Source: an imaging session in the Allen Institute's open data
# In the upper layers of a running mouse's visual cortex, contrast chooses which cells fire

Make a pattern sixteen times stronger and one might expect more of the visual cortex to respond. In this mouse, counted over a two-second showing, no more of it did. Of 715 excitatory neurons in the upper layers, about 14 were active on a blank screen, 23 during a faint grating of 5% contrast, and 19 during a bold one of 80%. The two gratings engaged largely different cells. As contrast rose, one set handed over to the next, and the response came sooner.

Speed complicated the handover. Some cells that seemed to want only faint patterns responded vigorously to bold ones, provided these moved fast. And the mouse, which ran for most of the hour, had its own view of contrast. It braked for a bold grating when bold gratings were rare, and mostly ran on through the same grating when they were common.

## The circuit and the experiment

Layer 2/3 of primary visual cortex receives visual signals from layer 4 and the thalamus, and passes its output to deeper layers and other cortical areas. Its pyramidal cells excite one another and are held in check by inhibitory interneurons. Two kinds may matter most here. Somatostatin (SST) cells inhibit pyramidal cells. VIP cells inhibit SST cells, and so release pyramidal cells.

Earlier work with similar gratings found that VIP cells respond at low contrast and SST cells at high contrast. It also found that layer 2/3 pyramidal cells, unlike deeper ones, respond more as a population to low contrast than to high (Millman et al., 2020, eLife). No interneurons were identified in this session, so every statement below about inhibition is an interpretation.

The mouse was a four-month-old female whose upper-layer excitatory neurons, marked by the gene Cux2, made the calcium indicator GCaMP6f. A two-photon microscope followed eight planes, 75 to 254 µm deep and 400 µm wide, about 9.5 times a second for 63 minutes. An "event" here is a calcium transient of more than six times a cell's noise, probably a burst of spikes, and an "active" cell is one showing such an event. The neuropil, the mesh of axons and dendrites between cell bodies, gave a second, pooled measure of local activity.

The mouse had no task. Head-fixed on a disc, it ran 80% of the time, at a median of 44 cm/s. It saw 1,091 gratings, each drifting in one of eight directions for two seconds and followed by one second of grey, along with 29 blank trials. Four blocks of 14 minutes alternated. In the first and third, contrast varied from 5 to 80% while the drift rate stayed at one cycle per second (1 Hz). In the second and fourth, contrast stayed at 80% while the rate varied from 1 to 15 Hz. Six minutes of plain grey divided the session in half.

Gratings reliably drove 250 cells, or 35%: 185 in the contrast blocks and 162 in the speed blocks, with 97 in both. These cells distinguished gratings better than chance and were active on at least a quarter of the showings of their best one. Almost no cell passed this test when responses were paired with the wrong trials.

## Different cells prefer different contrasts

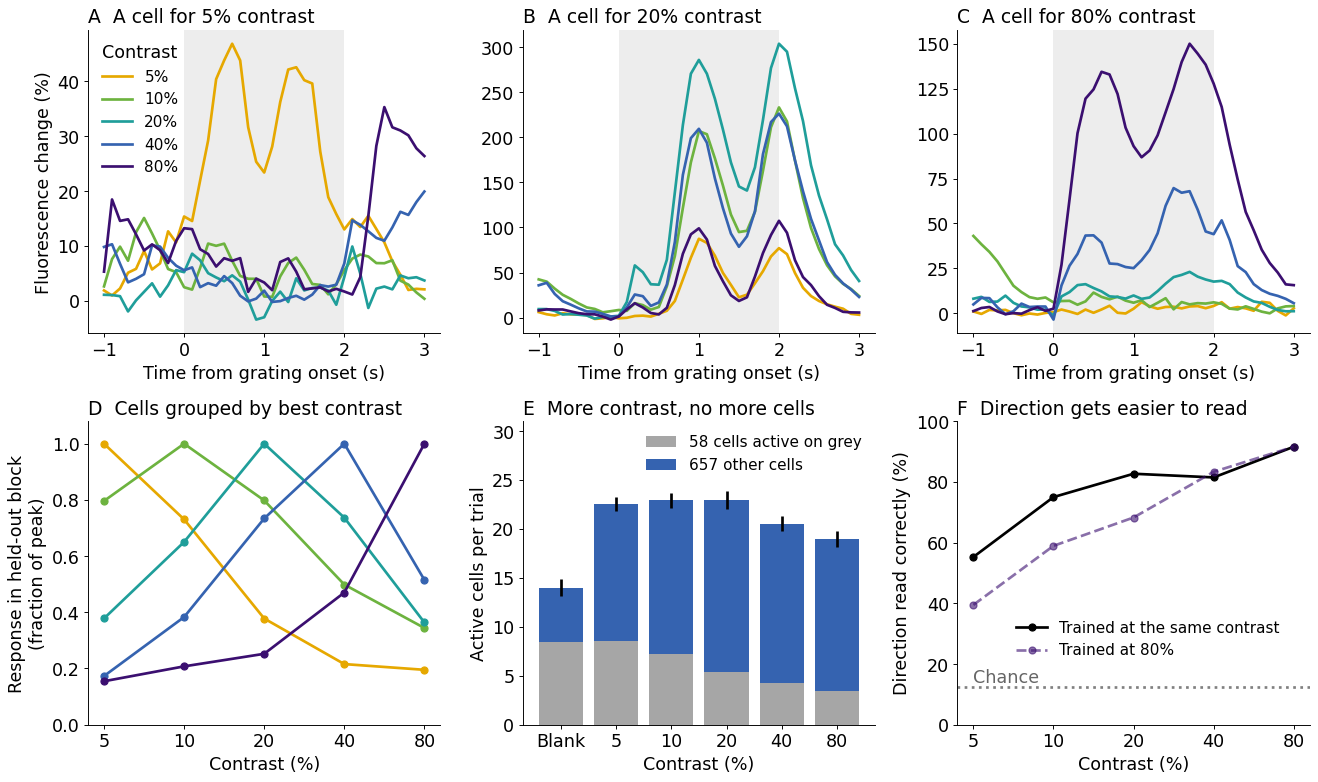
Of the 185 cells driven in the contrast blocks, only 55 preferred the highest contrast. Forty-one preferred 5%, 21 preferred 10%, 38 preferred 20% and 30 preferred 40%. Panels A to C show three clear examples, each at its best direction.

The preferences were broad but lasting. Between blocks that began 34 minutes apart, 84% of cells kept their best contrast to within one step, where chance would give 50%. Cells that preferred 20% or less in one block gave, in the other, only 29% of that response to the 80% grating. Some were tuned on both sides: those preferring 20% fell to 38% of their peak at the lowest contrast and to 36% at the highest (panel D). Millman and colleagues, using a different criterion, found very few cells tuned to middle contrasts. Here they were common.

Gains and losses nearly cancelled. The number of active cells rose from 14 on blank trials to 23 at 5% contrast, stayed there through 20%, and fell to 19 at 80% (panel E). That decline came almost entirely from the later contrast block. Timing also differed: in the first 0.4 s, about six cells began an event at 80% contrast and only three at 5%. The mouse slowing down did not explain the handover. On 80% trials with steady running, the cells that preferred low contrast still gave only 15% of their peak response.

The direction-specific patterns of activity at 5% and 80% were only weakly alike. With every cell weighted equally, their correlation was 0.09, against 0.32 and 0.53 for repeats of those same contrasts, although the strongest responders overlapped more. The stronger grating was better represented. A simple readout named its direction from a single held-out trial 92% of the time, against 55% for the faintest, where chance is 12.5% (panel F). A more efficient readout narrowed the gap, to 96% against 76%. The handover was also incomplete, since a readout trained at 80% was still right 39% of the time at 5%. Contrast bought promptness and reliability without adding active cells overall.

The likely mechanism is a race between excitation and inhibition. A cell would start firing when its visual input crosses threshold, and stop when inhibition, growing with contrast, overtakes that input. Cells with different balances of the two would occupy different stretches of the contrast range. The known switch from VIP to SST activity could supply the rising inhibition.

## A few cells are busy on grey, and contrast shuts them down

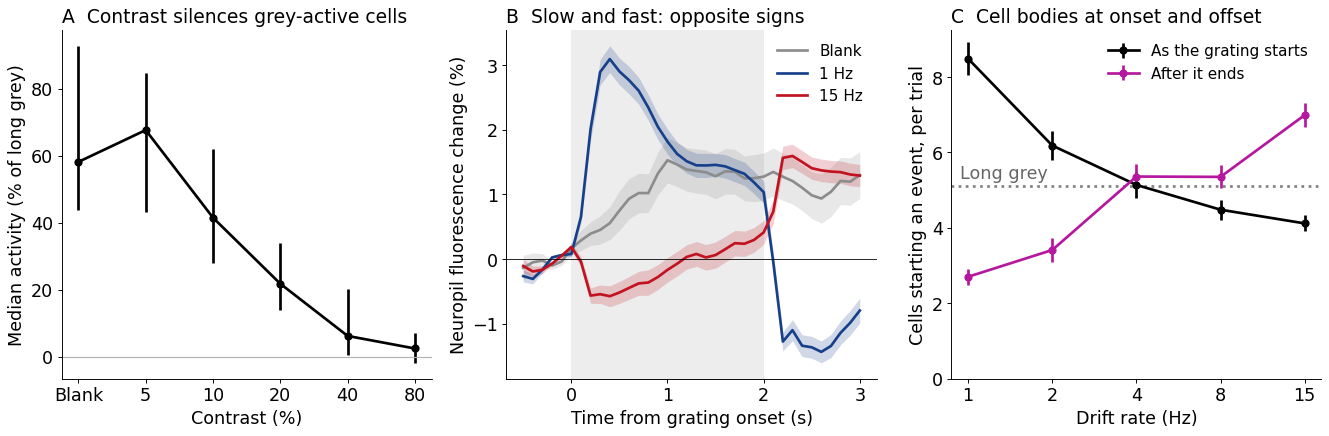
The layer was not silent when the screen was empty, but its activity belonged to a small group. During the six minutes of grey, 396 cells had no event at all. Just 58 cells, 8% of the population, had ten or more each, and together they produced 70% of all events.

Gratings turned these cells down step by step (panel A). On blank trials and at 5% contrast, the median cell kept about 60 to 70% of its long-grey activity. It kept 41% at 10% contrast, 22% at 20%, 6% at 40% and 2% at 80%. Fifty-two of the 58 lost more than half their activity to the strongest gratings. The curve was almost the same when only running trials were counted.

These cells look like the bottom rung of the contrast ladder. Twenty-two of them were also driven by some grating in the contrast blocks, and 15 of those preferred 5%. A plausible reading is that they rest close to threshold. A trace of the right pattern pushes them over it, and the broad inhibition recruited by a stronger pattern pulls them far below. Their silencing accounts for the fall in the total count at high contrast. Among the other 657 cells, the number active stayed between 14 and 18 at every contrast.

## Slow and fast gratings push the neuropil in opposite directions

At 80% contrast, a 1 Hz grating raised neuropil fluorescence by 2.7% early in the presentation. When it ended, the signal dropped within about 0.2 s to below its starting level, averaging −1.2% through the grey gap. A 15 Hz grating did the reverse. The neuropil dimmed by 0.5% at onset and jumped to +1.4% when the grating vanished (panel B above). Both speed blocks showed this reversal. On the few trials when the mouse stood still, the changes at the gratings' end remained, but the opening rise at 1 Hz was nearly gone: 0.4%, against 3.2% during running.

Cell bodies showed a similar crossing (panel C). On average, 8.5 cells began an event as a slow grating started and 2.7 after it ended. For the fastest grating the counts were 4.1, about the same as on a blank trial, and 7.0, about twice the blank count. More cells thus greeted the disappearance of a 15 Hz grating than its arrival. About two dozen responded consistently to its end, half of them grey-active cells, against a handful for the slow grating.

Blank trials put the neuropil's changes in perspective. With no grating at all, it crept up by about 1.1%, as if recovering from the steady procession of stimuli. Its jump after a fast grating is therefore mostly a return to the resting level. Its trough after a slow grating is a real deficit, although the count of cell bodies then was not reliably below that on blanks.

Both kinds of grating evidently suppress, since the grey-active cells fell to 3–7% of their usual activity at every drift rate. Probably a slow grating adds enough excitation to hide the suppression, and leaves behind something that outlasts it, such as depressed synapses or slow inhibition. A fast grating excites fewer cells at onset, so the suppression shows, and it lifts promptly.

## Responses to fast motion are slow to build up

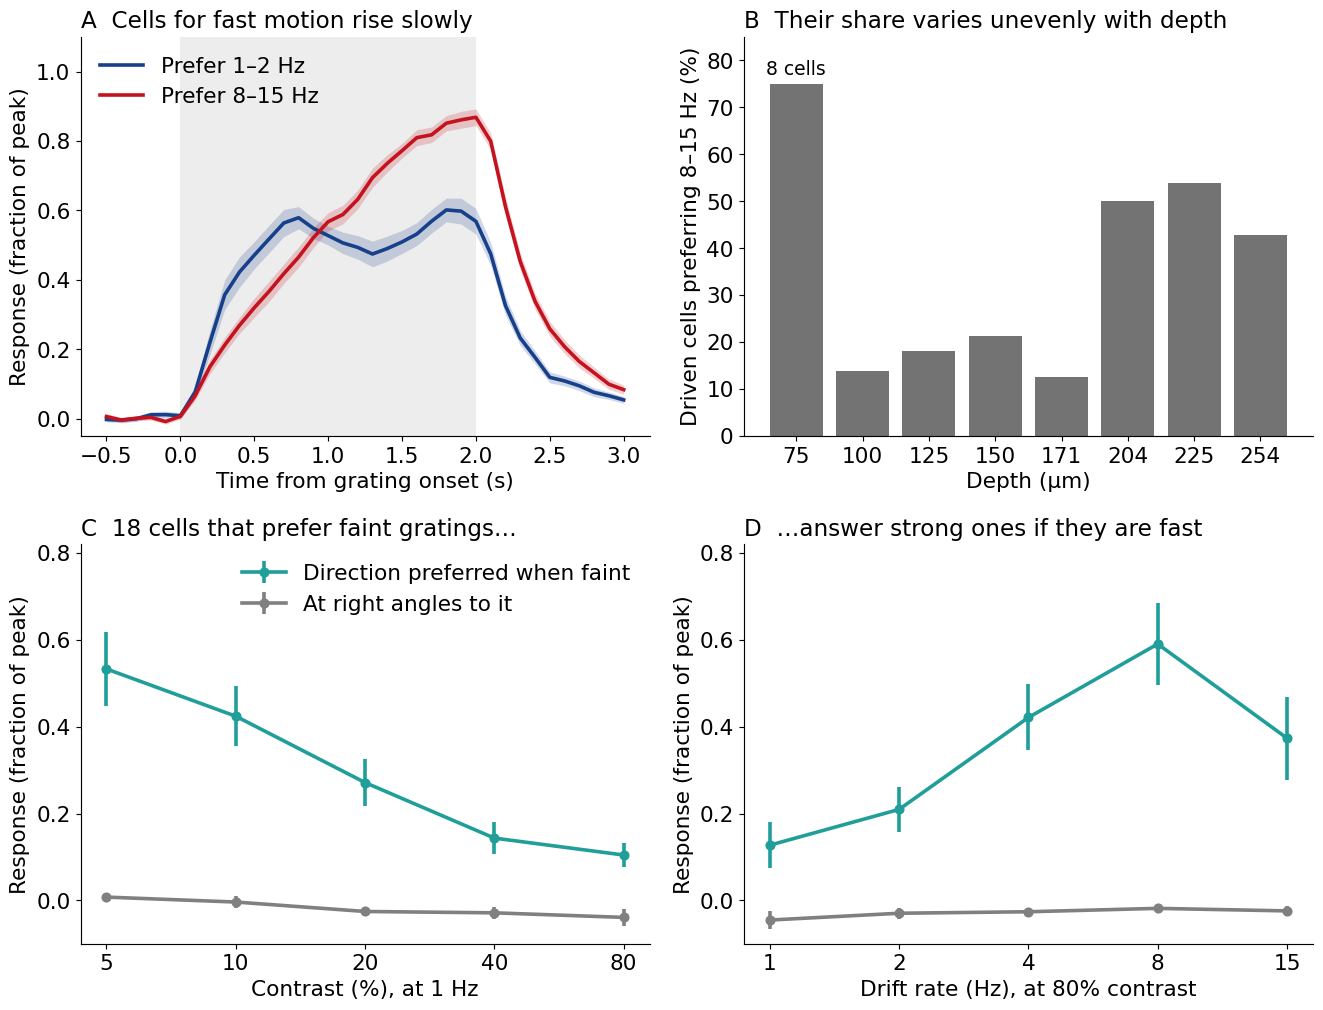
Although fast gratings drove the layer only weakly, they had their own specialists. Of the 162 cells driven in the speed blocks, 55 preferred 8 or 15 Hz, which is 200 or 375 degrees of visual angle per second. Their tuning was narrow. In held-out trials, cells preferring 8 Hz gave only 11% of their peak response at 1 Hz.

These cells took a median of 0.86 s to reach half their peak, and as a group were still climbing when the grating ended. Cells preferring 1 or 2 Hz took 0.45 s (panel A). The order in which cells came on repeated from one block to the other, with a rank correlation of 0.67. Much of the delay went with the stimulus: 49 cells that answered both kinds took 0.47 s at 1–2 Hz and 0.75 s at faster rates.

The calcium signal decayed in about 0.35 s, too quickly for steady firing alone to produce so long a climb. With that decay allowed for, the slow-preferring cells were about equally active in the two seconds, whereas the fast-preferring cells were only 60% as active in the first as in the second. The indicator, which favours sustained bursts, may exaggerate this growth. The cells may also be working against the early suppression visible in the neuropil.

Cells for faint gratings were late too: those preferring 5% contrast took 0.69 s to reach half their peak, against 0.28 s for those preferring 80%. At 1 Hz, part of any cell's delay is simply the wait for a stripe to arrive. Eighty-six of the 185 cells pulsed in time with the stripes, each at its own point in the cycle.

Fast-preferring cells were unevenly spread in depth (panel B). They made up about half of the driven cells at 204–254 µm and a sixth at 100–171 µm, but also six of the eight in the shallowest plane. Deeper layers are reported to hold fewer cells preferring slow drift (Muzzu and Saleem, 2021, Cell Reports). These eight planes, the deeper four less sharply imaged, do not establish such a gradient within layer 2/3.

## Some faint-preferring cells answer bold gratings that move fast

A cell that falls silent as contrast rises might be thought to reject high contrast altogether. Some did not. Of 62 cells that preferred 5 or 10% contrast at 1 Hz, 18 were driven by 80% gratings and preferred them at 4 Hz or faster (panels C and D above). That is 29%, not reliably more than among cells preferring higher contrasts, where the share was a fifth to a quarter.

These were large responses, a median of about 1.5 times the cell's best response to a faint grating. Fourteen of the 18 preferred exactly the same one of the eight directions in both cases, where chance would give about two. That agreement makes it unlikely that two overlapping neurons were mistaken for one.

One guess is that these cells receive input tuned to fast motion, so sensitive that even a faint slow grating can drive them while inhibition is low. A bold slow grating would add more inhibition than excitation, and a bold fast one would tip the balance back. Preferred contrast might then depend on speed, but faint fast gratings were never shown.

The tempting generalisation, that the cortex treats a fast grating as a faint one, fails. Most faint-preferring cells did not cross over. Across the population, the pattern evoked by a 5% grating resembled that of a bold 8 Hz grating no more than that of a bold slow one, with both correlations below 0.2.

## The mouse brakes for a bold grating mainly when it is rare

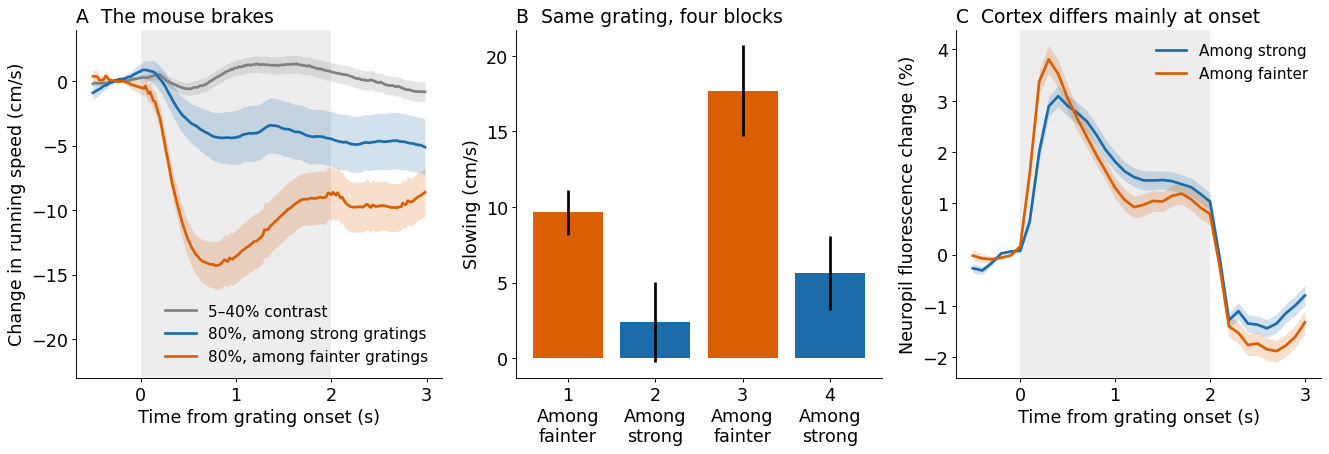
One stimulus, the 80% grating at 1 Hz, made up about one trial in five in all four blocks. Among fainter gratings it made the running mouse slow by 14 cm/s, from a starting speed of 38 cm/s, averaged over 86 trials. The slowing was half complete a third of a second after onset. A 40% grating cost only 2 cm/s, and fainter ones nothing.

Among other bold gratings, the identical stimulus slowed the mouse by just 4 cm/s over 92 trials (panel A). Across the four blocks the slowing was 10, 2, 18 and 6 cm/s (panel B), so a steady loss of interest over the hour cannot explain it. The difference also survived matching the starting speeds. The reaction may habituate when strong stimuli come every three seconds. Order could contribute too, since the contrast blocks opened each half of the session and the gap narrowed late in the blocks.

The imaged cells barely shared this dependence on context. Summed activity over the grating was the same in both settings, and the 41 cells that responded most strongly to it differed by a median of 2%. The clearest difference came at the very start. Between 0.1 and 0.3 s, as braking was getting under way, the neuropil rose by 2.9% among fainter gratings and by 1.9% among bold ones (panel C). Cell bodies showed this less consistently. From trial to trial, a larger onset response went only weakly with harder braking, with correlations of 0.12 to 0.25 depending on the signal.

Sudden light is known to arrest running mice through the superior colliculus, helped by a projection from visual cortex (Liang et al., 2015, Neuron). The braking here may be a mild form of that reflex. The opening volley of layer 2/3, which doubled from 5% to 80% contrast, could contribute. Yet a 40% grating evoked four-fifths of that volley and almost no braking, so the decision probably falls to circuits beyond these cells.

## Events are rare, and running acts like a switch

All of this was carried by very little activity. The median cell had 13 events in 63 minutes, and 69 cells had none. The busiest tenth produced 54% of the roughly 30,000 events. A typical event lasted 0.55 s at half height and raised fluorescence by about 50%, while the largest 1% raised it by about 400% or more. An average grating found 2.6% of cells active. Driven cells were correspondingly choosy: turning the direction by 45 degrees cut the median response to under a tenth. Single spikes mostly escape this measure, so these numbers describe the sparseness of bursts.

Responses to effective gratings were 1.6 times larger during running than during stillness, and running raised them in all four blocks. Above 10 cm/s, going faster added nothing. Such a gain is well known (for example Pakan et al., 2016, eLife), and its step-like form suggests a change of brain state more than a measurement of speed.

There was at most a faint sign of that change before the mouse moved. Across 40 starts, the share of cells in an event went from 1.4% one to two seconds beforehand to 1.7% in the last half second, a rise at the edge of chance, and reached 2.1% once running was under way. Neither the neuropil nor any single cell reliably led the start, and activity also rose briefly after stops. Arousal around changes of behaviour would fit this, though pupil size was not available to test it.

Because this mouse so seldom stood still, the whole account is chiefly one of a running animal's cortex. In that state, in this one patch, a faint grating kept about as many cells active over two seconds as any grating did. Making it stronger or faster changed which cells responded, and when.

